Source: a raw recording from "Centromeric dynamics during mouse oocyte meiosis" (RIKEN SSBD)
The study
Confocal time-lapses of mouse oocytes in meiosis, on SUMO, PIAS ligases, Sgo2 and PP2A at centromeres, and on centromeric cohesion.

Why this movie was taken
It is one of several recordings of oocytes expressing mEGFP-Rec8f-mCherry-CENP-C, two tags at kinetochores joined by what is, by its name, a cleavable Rec8 fragment. A parallel set uses a version named non-cleavable (nc). Left: fluorescence, maximum projection of 5 planes 3.9 µm apart; green is mEGFP and magenta mCherry, probably both on the fusion (the archive's colour key seems copied from another set), so overlap looks white. Right: transmitted light, middle plane. Each panel is 35 µm wide, 0.138 µm per pixel. 165 frames, about 2.03 min apart, 0 to 332.7 min; no clock is printed and the meiotic stage at the start is not recorded. Whole-field jumps are probably re-centring by the microscope. Images are smoothed, gamma 0.8, with one fixed contrast per channel; a weak channel can show mostly background. Bleaching is uncorrected, and wide plane spacing can make spots dim or vanish.

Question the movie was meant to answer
Not stated; presumably, how do the two tags' signals at kinetochores compare over time, and does their relation change during meiosis?

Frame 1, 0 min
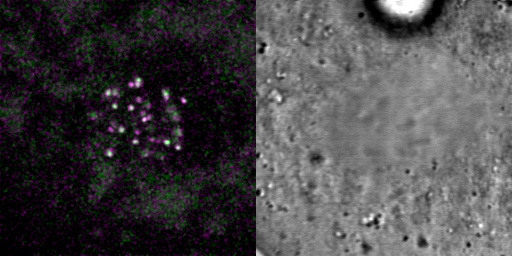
A mouse oocyte in meiosis I carries 20 bivalents, homologous chromosomes held together by Rec8 cohesin along their arms. Sister kinetochores normally act as a unit and attach to one spindle pole. When the checkpoint is satisfied, APC/C frees separase, which cuts arm Rec8 so homologs part. Sgo2 recruits PP2A, which keeps centromeric Rec8 dephosphorylated and resistant to cutting until meiosis II.

The fusion is probably a separase sensor placed at kinetochores. CENP-C anchors it, and cutting Rec8f should release mEGFP into the cytoplasm while mCherry stays bound. A fall in mEGFP relative to mCherry at anaphase would therefore report cleavage close to the protected centromere, whereas bleaching could dim either tag without any cut.

The oocyte has condensed, separate chromosomes, and most of its roughly two dozen visible kinetochores carry both tags, so much of the sensor appears intact. Some spots look richer in mCherry, but weak signal and noise make cleavage a poor inference from one frame. The kinetochores scatter over about 12 µm within a smooth, organelle-poor zone that is probably the spindle, with no nuclear outline or nucleolus visible. They form neither a tight plate nor two separated groups, which best fits prometaphase or metaphase I.

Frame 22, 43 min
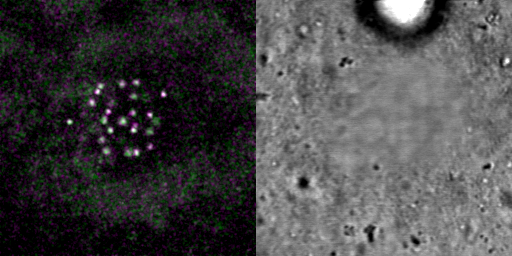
The oocyte's bivalents are probably already being stretched along one spindle axis in prometaphase or metaphase I, and no homologs separate over these 43 minutes. Kinetochores keep changing places over roughly 12-13 µm, yet from 0 to 28 min they show a preferred separation of about 4 µm along the long axis of the organelle-poor zone, which is already about 20 µm long and 15 µm wide. That is what homologous kinetochores pulled toward opposite poles would give, so a bipolar spindle probably exists from the start, although single pairs cannot be followed. Attachments may still be tested and corrected, and some apparent shuffling could be kinetochores changing depth. At 43 min one kinetochore lies several micrometres outside the main group, possibly on a poorly aligned bivalent.

Most visible kinetochores retain both mEGFP and mCherry, so much of the sensor still looks uncut. Several look richer in mCherry around 20-28 min, yet the tags are nearer balance by 43 min. This reversal argues against progressive cleavage and fits noise or focus. An intact sensor is expected before anaphase, because securin and cyclin B-Cdk1 normally restrain separase until APC/C activation.

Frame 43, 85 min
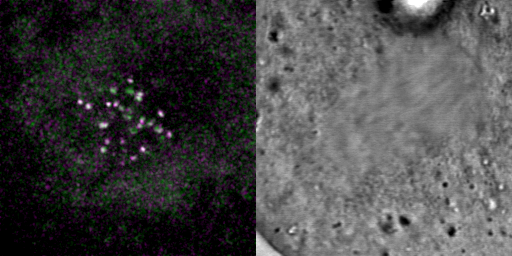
The oocyte keeps its spindle along the same axis in prometaphase or metaphase I rather than building a new one. The organelle-poor spindle zone looks longer at about 65 min, near 27 µm, with faint striations along it that are probably aligned microtubule bundles, but it varies between about 21 and 27 µm and is back near 22 µm by 85 min. Mouse oocytes lack centriolar centrosomes, so they build this bipolar array from many organising centres and motor-driven microtubule sorting. The spindle rocking into and out of the imaged plane could produce much of the variation.

The kinetochores still scatter over about 12 µm and keep changing neighbours. Until about 59 min they again favour a separation of about 4 µm close to the zone's axis, as stretched bivalents would; afterwards the preference is too weak to detect. No kinetochore now lies as far from the group as the outlier at 43 min, which may have been drawn in, although it cannot be tracked with confidence.

Most kinetochores still carry both mEGFP and mCherry. Their balance varies from spot to spot without sustained mEGFP loss, so there is no sign of separase activation.

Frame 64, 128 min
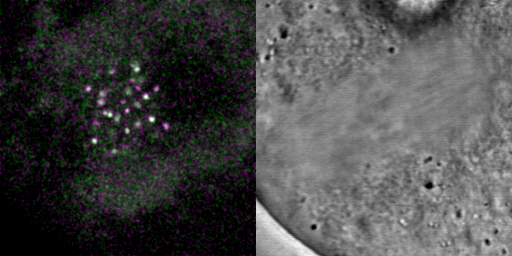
The oocyte has lengthened its organelle-poor spindle zone, while its kinetochores remain one population around the middle, consistent with late prometaphase or metaphase I. The zone grows from about 22 µm at 85 min to 30-34 µm by 110-128 min, striated along its length and still about 13 µm wide. Microtubule sliding by kinesin-5 probably helps lengthen the spindle, although tilting into the imaged plane could contribute. Meiosis I spindles are about 20 µm long in other mouse oocytes (PMC6959240), so the zone is probably larger than the microtubule array itself.

The zone's near end now lies within about 5 µm of the visible cortex, while the kinetochores stay roughly 20 µm from it. One end has therefore come close to the cortex, but migration of the chromosomes toward it is not seen.

The kinetochores occupy roughly 10-12 µm, and no two sets move apart. They again favour a separation of about 3.5 µm along the zone's axis, as expected when homologous kinetochores are pulled toward opposite poles; even aligned bivalents therefore spread them along the axis.

Most kinetochores retain both mEGFP and mCherry. Spots rich in one tag come and go without sustained mEGFP loss, so separase cleavage remains undetected.

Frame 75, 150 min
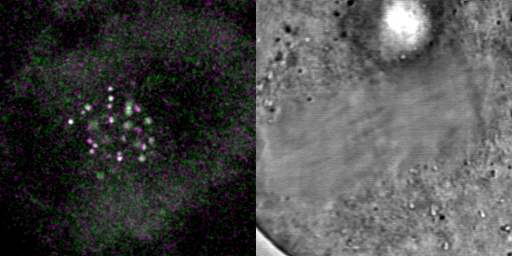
The oocyte is still holding its homologs together within a bipolar spindle, with no sign of anaphase I. Its kinetochores remain midway along an organelle-poor zone still 31-34 µm long, so the lengthening seen earlier has levelled off. At 140-142 min they fall into two bands about 5 µm apart, one toward each end of the zone. This is what bi-oriented bivalents would produce, as microtubules pull homologous kinetochores apart while arm cohesin resists. The bands blur at 144-146 min, show again at 148 min and blur by 150 min, always at about the same spacing, so they reflect a stretched plate seen side-on and not separation. At 150 min one kinetochore lies about 2 µm beyond its neighbours, toward the pole nearer the cortex, perhaps on an imperfectly aligned bivalent.

The kinetochores stay roughly 20 µm from the nearest visible cortex, after allowing for the shifted field, so the chromosomes have not moved toward it in this interval, although the zone's near end lies only a few micrometres from it.

Most kinetochores keep both tags, and several look richer in mEGFP, the opposite of what sensor cleavage should give. Separase therefore still appears restrained.

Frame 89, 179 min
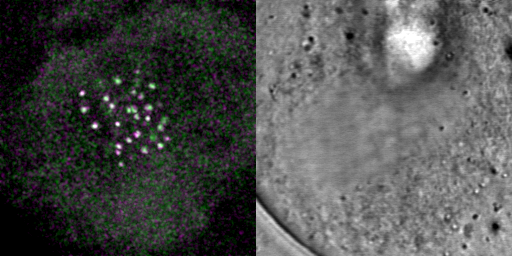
The oocyte is still in metaphase I or late prometaphase, with no homolog separation. Its kinetochores mostly keep a span of about 10 µm along the spindle axis, and around 164-166 min many again lie in two loose bands that intermix instead of parting. From about 173 min they favour a separation of about 5 µm along this axis, as expected of bi-oriented bivalents under tension. The outlier of 150 min has probably rejoined the group. At 174-179 min a row of about three kinetochores lies on the cortex-facing side, without a matching set leaving the other way.

Granular cytoplasm replaces much of the organelle-poor zone's cortex-distal end by 174 min, cutting its length from about 30 to 23 µm within a few frames. The cortex changes appearance too, so a focus shift or spindle tilt is likelier than true shortening. Kinetochores remain 19-21 µm from the cortex, so movement toward it is not evident.

Most kinetochores retain both tags, and several are mEGFP-rich, so sensor cleavage remains undetected. The haze in the surrounding cytoplasm brightens in both channels together, so it does not report mEGFP set free by cutting.

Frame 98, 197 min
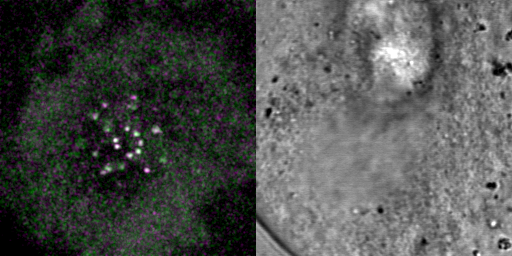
The oocyte still holds its homologs together, with no anaphase I: its kinetochores remain one mixed population and no two sets move steadily apart. Through about 191 min they favour a separation of about 4.5 µm along the spindle axis, the mark of stretched bivalents lying nearly in the imaged plane. The row facing the cortex at 179-185 min blends back into the group by about 187 min, so those kinetochores were not the front of a separating set. By 197 min the kinetochores occupy about 10 µm, against about 12 µm earlier. Fewer are visible, however, so some have probably left the sampled planes, and this is weak evidence for tighter alignment.

The organelle-poor zone looks longer again, about 26 µm with clear striations, at about 187 min, then about 20 µm and smoother by 197 min. That reversal supports spindle tilt or focus change over real changes in spindle length. The kinetochores stay about 20 µm from the visible cortex, so no movement toward it is seen in this plane.

Most visible kinetochores keep both tags. A few look mCherry-rich, others mEGFP-rich, with no shared shift that would indicate separase cleavage.

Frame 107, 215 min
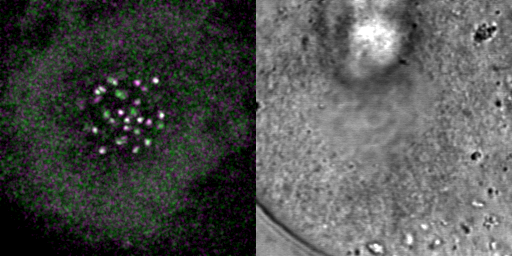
The oocyte's spindle is probably tilting toward the viewing axis, with its homologs still held together and no anaphase I. The preferred separation between kinetochores shortens to about 3 µm at 203-211 min and 2.4 µm by 215 min, still along the former spindle axis, while the organelle-poor zone shrinks from about 20 to 15 µm and becomes round. Foreshortening of stretched bivalents and of the spindle explains both, although a focus shift could contribute to the zone's change.

The kinetochores spread into a rounded, open array about 10-12 µm across, most clearly at 203-209 min, when many lie around the rim and others inside. This fits a belt or plate of bivalents seen obliquely; in other mouse oocytes, chromosomes move to the rim of the spindle equator and form a prometaphase belt (PMC12457643). The kinetochores' persistent scatter may therefore partly reflect viewing angle.

More kinetochores are visible than at 197 min, so their apparent compaction then was probably incomplete sampling. They remain about 20 µm from the visible cortex.

Most kinetochores still carry both tags, and differences between spots show no common loss of mEGFP. The sensor therefore gives no sign that separase is active.

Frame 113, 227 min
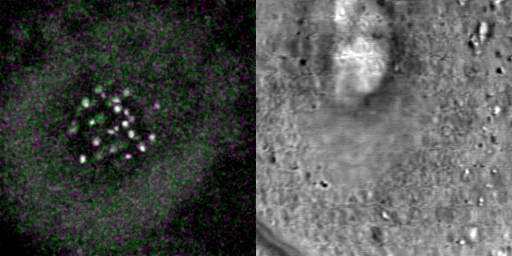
The oocyte is still holding its homologs together 12 minutes on, with no anaphase I. Its open array of kinetochores, about 10-12 µm across, now has a clear internal order: many have a neighbour about 2.1-2.4 µm away along the former spindle axis. The short, parallel oblique rows at 225 min are probably these pairs lined up, the two homologous kinetochores of each bivalent offset the same way in a tilted spindle. The rows lose their regularity by 227 min, but the shared offset persists, so no coherent set is travelling toward a pole. Microtubule forces probably jostle the bivalents while arm cohesin keeps homologs linked, although kinetochores passing between sampled planes also alter the pattern.

The organelle-poor zone stays broad and rounded, with fainter striations, which still fits a spindle seen obliquely. Kinetochores remain about 20 µm from the visible cortex, so migration within this plane is not evident.

Many kinetochores look mEGFP-rich at 217-219 min, but several look balanced or mCherry-rich by 223-227 min. Blurred kinetochores between planes tend to look mEGFP-rich, so such swings probably follow depth; separase activation would need a sustained, shared loss of mEGFP.

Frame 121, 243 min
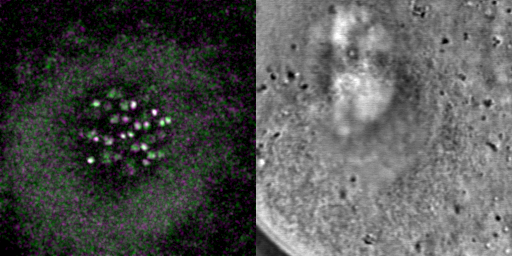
The oocyte is still holding its homologs together, with no anaphase I after another 16 minutes, and its spindle probably keeps tilting toward the viewing axis. The shared offset between neighbouring kinetochores shortens from about 2.0 µm at 227-231 min to 1.4 µm at 240-244 min and swings in direction, as expected if the two ends of each bivalent come to lie one above the other. Separating homologs should instead form two sets with a widening gap. The array narrows to about 8-9 µm across one direction at 233 min, then spreads to about 12 µm by 241-243 min as a single mixed population with several rough rows. More kinetochores are visible than at 227 min, so better sampling may explain part of the spread.

The organelle-poor zone looks smaller and less distinct by 241-243 min, but a blurred bright body increasingly overlaps its cortex-distal side, so spindle shrinkage cannot be inferred. The kinetochores remain about 20-21 µm from the visible cortex, again without migration.

Many kinetochores look mEGFP-rich at 229-233 min, then the tags become more balanced or mixed. Most still carry both at 243 min, giving no sustained sign of separase cleavage.

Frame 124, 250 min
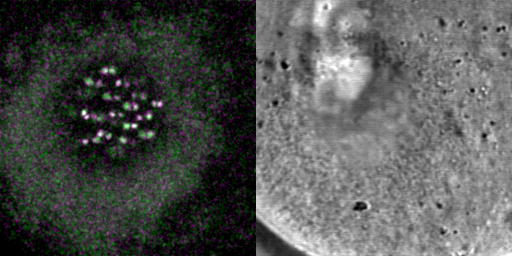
The oocyte is still holding its homologs together, with no anaphase I. Its kinetochores remain one open array about 11 µm across, and no widening gap divides it into two sets.

Many kinetochores now lie in close pairs about 1.1 µm apart, and the pairs share one direction across the whole array. The spacing continues the steady shortening of the previous half hour, so the pairs are most likely the two homologous kinetochores of each bivalent, at different depths in a spindle that points nearly along the viewing axis. Sister kinetochores resolved side by side could also sit this close, but they have no reason to share one direction or to close up together. Neighbouring chromosomes overlapping in projection may explain single cases. Some pairs keep similar positions from 247 to 250 min, which suggests that some earlier reshuffling came from changing focus or tilt as well as chromosome movement.

The kinetochores stay about 21 µm from the visible cortex, so the spindle has not moved toward it in this plane. Several look mCherry-rich at 245 min, but most again carry both tags by 247-250 min. This reversal gives no sign of sustained separase cleavage.

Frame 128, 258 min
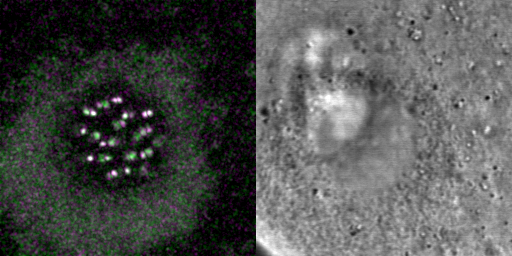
The oocyte's spindle now points nearly along the viewing axis, with its kinetochores in one rounded array about 10 µm across and no two sets parting. Closely spaced pairs are widespread by 258 min and nearly all lie in the same direction, 0.8-1.1 µm apart. The two homologous kinetochores of each bivalent, sitting at different depths and offset the same way by a slight remaining tilt, would produce exactly this. Resolved sister kinetochores remain possible for single pairs but do not explain the shared direction. The rounded organelle-poor zone fits such a view.

Homologs parting straight along the viewing axis would be hard to see in a projection. It is unlikely here, because both members of many pairs are still sampled and the array has not drawn together as an anaphase set would. The blurred bright body beside the spindle zone cannot be identified.

Also against cleavage, most kinetochores retain both tags at 258 min, and mEGFP-rich spots at 254-256 min show no shared mEGFP loss. Their distance from the visible cortex is essentially unchanged.

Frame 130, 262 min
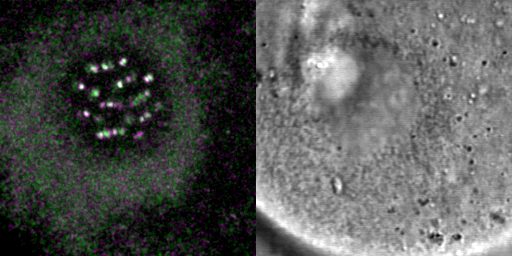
The oocyte still shows no clear anaphase I: its kinetochores remain one rounded array about 10-11 µm across, with no widening gap. Some of the close pairs seen at 258 min are harder to pick out at 260 min, and by 262 min several kinetochores line up in short rows of three or four with a shared tilt. The spacing within the rows is about 0.9 µm, the same as within the pairs, so the rows are probably pairs of homologous kinetochores from neighbouring bivalents falling in line in a spindle seen almost end-on.

Pale oval bodies about 2 µm long appear faintly within the organelle-poor zone at 260-262 min, overlapping the kinetochore array. They may be condensed chromosomes, which would fit a spindle viewed obliquely or end-on, but they cannot be matched to individual kinetochores.

One kinetochore at the array's edge looks mCherry-rich at 262 min, yet most keep both tags, so there is no shared mEGFP loss to signal separase cleavage. The array stays roughly 20-21 µm from the visible cortex.

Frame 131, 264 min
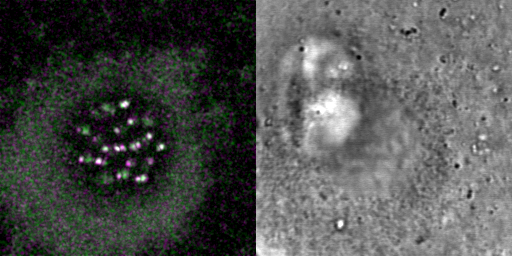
The oocyte still shows no clear anaphase I: its kinetochores keep a single rounded array about 10-12 µm across, with no gap opening through it. The array, nearby cytoplasm and bright body all shift together in the field by about 5-6 µm, so this is re-centring rather than spindle migration. Most of the cortex is now out of view, and its distance can no longer be measured well.

Within the array, the short rows of 262 min have rearranged, and about six or more kinetochores now form a gently curved line across the middle. Bivalents at different depths in a tilted spindle could project this way, so it is not evidence of a metaphase plate or of homologs parting.

The faint bodies in the organelle-poor zone persist, which modestly supports condensed chromosomes. Most kinetochores keep both tags; a few faint ones look mEGFP-rich and others mCherry-rich, without the shared mEGFP loss expected from separase cleavage.

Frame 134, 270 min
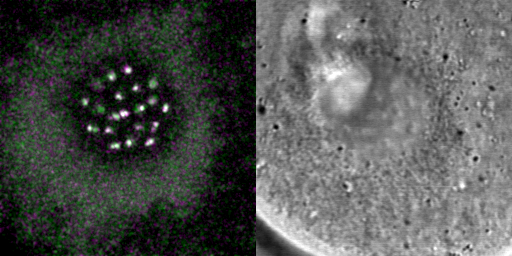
The oocyte still shows no clear anaphase I, and its spindle probably comes closer to pointing straight along the viewing axis. Its kinetochores form one rounded array about 11 µm across. The curved line of 264 min comes and goes, so it was a passing alignment and not a plate edge. The close pairs run together, and by 270 min roughly 20-22 fairly evenly spaced sites fill the array, some of them elongated or barely split. That is the number expected if 20 bivalents are viewed along the spindle axis with the two kinetochores of each projecting onto one spot. Some kinetochores may be missed between planes or overlap, so the match is not proof, but the pairs closed up gradually and together, as a tilt would close them.

The cortex is back in view about 21-22 µm from the array's centre, supporting the re-centring reading and giving no sign of migration toward it.

Several kinetochores look mEGFP-rich at 268-270 min and most keep both tags, so the sensor still gives no sign of separase cleavage.

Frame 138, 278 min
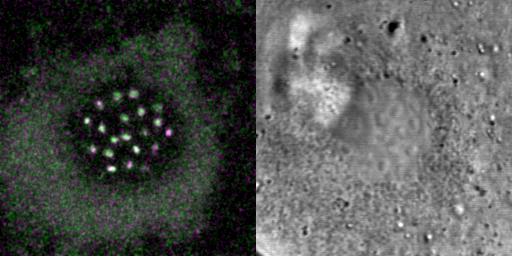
The oocyte's bivalents are probably settled in a metaphase I plate, now seen nearly face-on. Small rounded and oval bodies about 1.5-2 µm across, several with loop-like outlines, become clear in the organelle-poor zone from about 270-274 min. They are most likely condensed chromosomes: bivalents with chiasmata can be ring-shaped, although transmitted-light optics can also make edges look like loops, and better focus may have revealed them.

From 274 to 278 min, about 20 kinetochore sites, one for each expected bivalent, largely keep their relative positions within an array about 10-11 µm across and lie about 2.5 µm from their neighbours, as expected if microtubules hold each bivalent in place. Almost none are doublets now, so the two homologous kinetochores of each bivalent probably project on top of each other. One set leaving the sampled planes could also halve the count, but the gradual closing of the pairs beforehand makes that less likely, and the array has not drawn together as in anaphase I.

The whole field shifts at 278 min, consistent with re-centring. One edge kinetochore looks mCherry-rich, but many remain balanced or mEGFP-rich, giving no shared sign of separase cleavage.

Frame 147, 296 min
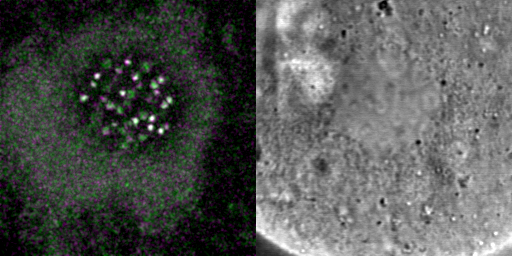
The oocyte still shows no clear anaphase I, and its bivalents probably remain in a metaphase plate whose axis is tilting away from the viewing direction again. About 20 kinetochore sites at 278-280 min open from 284 min into many close doublets, about 1.1-1.3 µm apart by 288-292 min, which share one direction different from that of the earlier doublets. By 296 min the oocyte has about 30 or more distinguishable sites, bright and faint intermixed over about 12 µm. That approaches the 40 kinetochores of 20 bivalents, so both homologous sets are probably sampled, at different depths; at 278 min they most likely lay one behind the other. Sister kinetochores splitting would not be expected to share a direction, and homologs parting in depth should not leave the array equally wide.

Ring-like bodies, probably bivalents, are clear at 288-292 min and strengthen the chromosome reading. Fewer are visible by 296 min, probably through refocusing.

Some kinetochores look mCherry-rich at 288-292 min, but by 296 min the balance is mixed again and most retain mEGFP, giving no sustained sign of separase cleavage.

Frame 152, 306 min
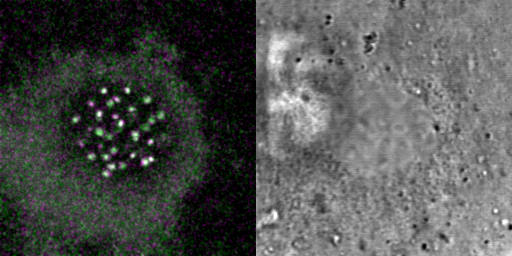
The oocyte probably still holds its bivalents in a metaphase I plate seen nearly face-on, with no clear anaphase I. Its kinetochores stay in one rounded array about 12 µm across, and from about 300 to 306 min many keep recognisable neighbours, as expected if opposing microtubule pulls balance at each bivalent. About 30 sites remain visible at 306 min. Fewer are close doublets than at 292 min because the shared offset between partners has widened to roughly 1.3-1.7 µm in much the same direction, as continued tilting of the spindle would do. Homologs parting in depth are unlikely, since the array keeps its width and both sets stay sampled.

Many ring-like bodies, again probably bivalents, reappear by 304-306 min, supporting refocusing as the reason they faded at 296 min. The array and surrounding cytoplasm shift together at 306 min, so this is re-centring, not migration.

Several kinetochores look mCherry-rich at 298 min, but most again show both tags by 306 min. The surrounding cytoplasm has a haze in both channels, perhaps autofluorescence or unbound fusion; it does not become richer in mEGFP over these minutes, so separase cleavage remains undetected.

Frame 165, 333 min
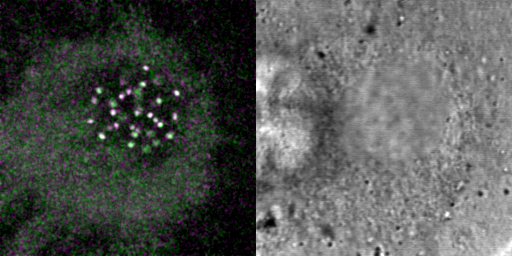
The oocyte ends the recording with no clear anaphase I. Its bivalents are most likely still under balanced spindle tension: nearly 30 kinetochore sites remain at 333 min, bright and faint intermixed over about 12 µm, as at 306 min. They change neighbours, and their shared offset widens from about 1.7 to nearly 3 µm in roughly one direction. The spindle is therefore probably tilting further from end-on, as neither set visibly leaves and the array does not draw together.

The organelle-poor zone broadens from about 12 to 15 µm by 325-333 min, while its ring-like bodies, still clear at about 317 min, give way to small dark spots. Because the kinetochore array does not widen with it, tilt or refocusing within the spindle is likelier than spindle growth. The visible cortex stays more than 20 µm away.

Haze surrounding the spindle and fading outward probably includes autofluorescent mitochondria, which form a layer around the spindle in other mouse oocytes (PMC6959240).

Kinetochores look mEGFP-rich at 310 min and several mCherry-rich at 329 min, but most carry both tags at the end. The sensor therefore shows no sustained cleavage, consistent with separase still being inhibited; whether cleavage follows at anaphase remains unanswered.

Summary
In meiosis I, the oocyte's spindle pulls homologous kinetochores apart while arm Rec8 holds the bivalents together, until APC/C frees separase. The stage here is inferred: a central spindle region, stretched kinetochore pairs and ring-like bodies, probably bivalents, favour late prometaphase or metaphase I.

From 0 to 28 min the kinetochores scatter over about 12 µm but already favour a separation of about 4 µm along the organelle-poor zone's long axis, so a bipolar spindle with stretched bivalents probably exists from the start. The zone lengthens intermittently to 30-34 µm by 110-150 min. Kinetochores form two bands about 5 µm apart at 140-148 min without parting. From about 190 min the spindle probably tilts toward the viewing axis: the zone shrinks to a 12-15 µm circle and the shared kinetochore offset falls from 4.5-5 µm (173-191 min) to 2.4 (215), 1.1 (250) and about zero (272-280 min), when some 20 sites, one per bivalent, remain. It then reopens in another direction, to about 1.1 µm at 288 and 3 µm at 333 min. The array stays about 12 µm wide, so anaphase I is unlikely to have occurred, even in depth. The kinetochores stay about 20 µm from the visible cortex wherever it can be measured.

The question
The movie answers this for the period before anaphase only. Most kinetochores carry both mEGFP and mCherry throughout. The mEGFP share of their signal swings by a few percent from frame to frame without memory, and blurred, out-of-plane kinetochores look mEGFP-rich, so most swings reflect depth and noise. Beneath them the share drifts from about 46 to 51%, the opposite of cleavage and perhaps mCherry bleaching. Other recordings show what cleavage looks like: in another Rec8f oocyte of the same day (L3) the share falls from about 54 to 40% within 25 minutes as the kinetochores leave metaphase, while in a non-cleavable oocyte (L1) it stays near balance as homologs separate. No such fall occurs here, which fits restrained separase. Whether the relation changes at anaphase in this oocyte is not answered. Bleaching and display scaling are uncorrected, and only one recording of each anaphase type was compared.

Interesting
1. The kinetochores form close doublets that share one direction (244-262 and 284-302 min) and merge in between. They are most likely the two homologous kinetochores of each bivalent, superimposed when the spindle is end-on. I am fairly confident, because sisters would not open and close together. Finer z-steps with a chromosome marker would confirm it.

2. The spindle apparently turns from nearly in-plane to end-on in about 90 minutes and then tilts back by perhaps 35 degrees, assuming constant stretch. This could be rotation within the cytoplasm, whole-oocyte rolling, or a delayed or light-stressed cell; two other Rec8f oocytes (L4 and L9) also show no clear anaphase in 333 and 540 min. I am confident of the changed view, not its cause. Labelled tubulin and whole-oocyte volumes, with low-light controls, would test it.

3. Haze around the spindle region brightens more than threefold from 0 to about 300 min, in both channels, partly because the view becomes end-on; the brightest haze anywhere in the field only doubles. It may be autofluorescent mitochondria, which surround the spindle in other mouse oocytes (PMC6959240), or unbound fusion excluded from it. It does not brighten in L4. The rise is clear, its source uncertain. A mitochondrial dye and oocytes without the fusion would separate these.

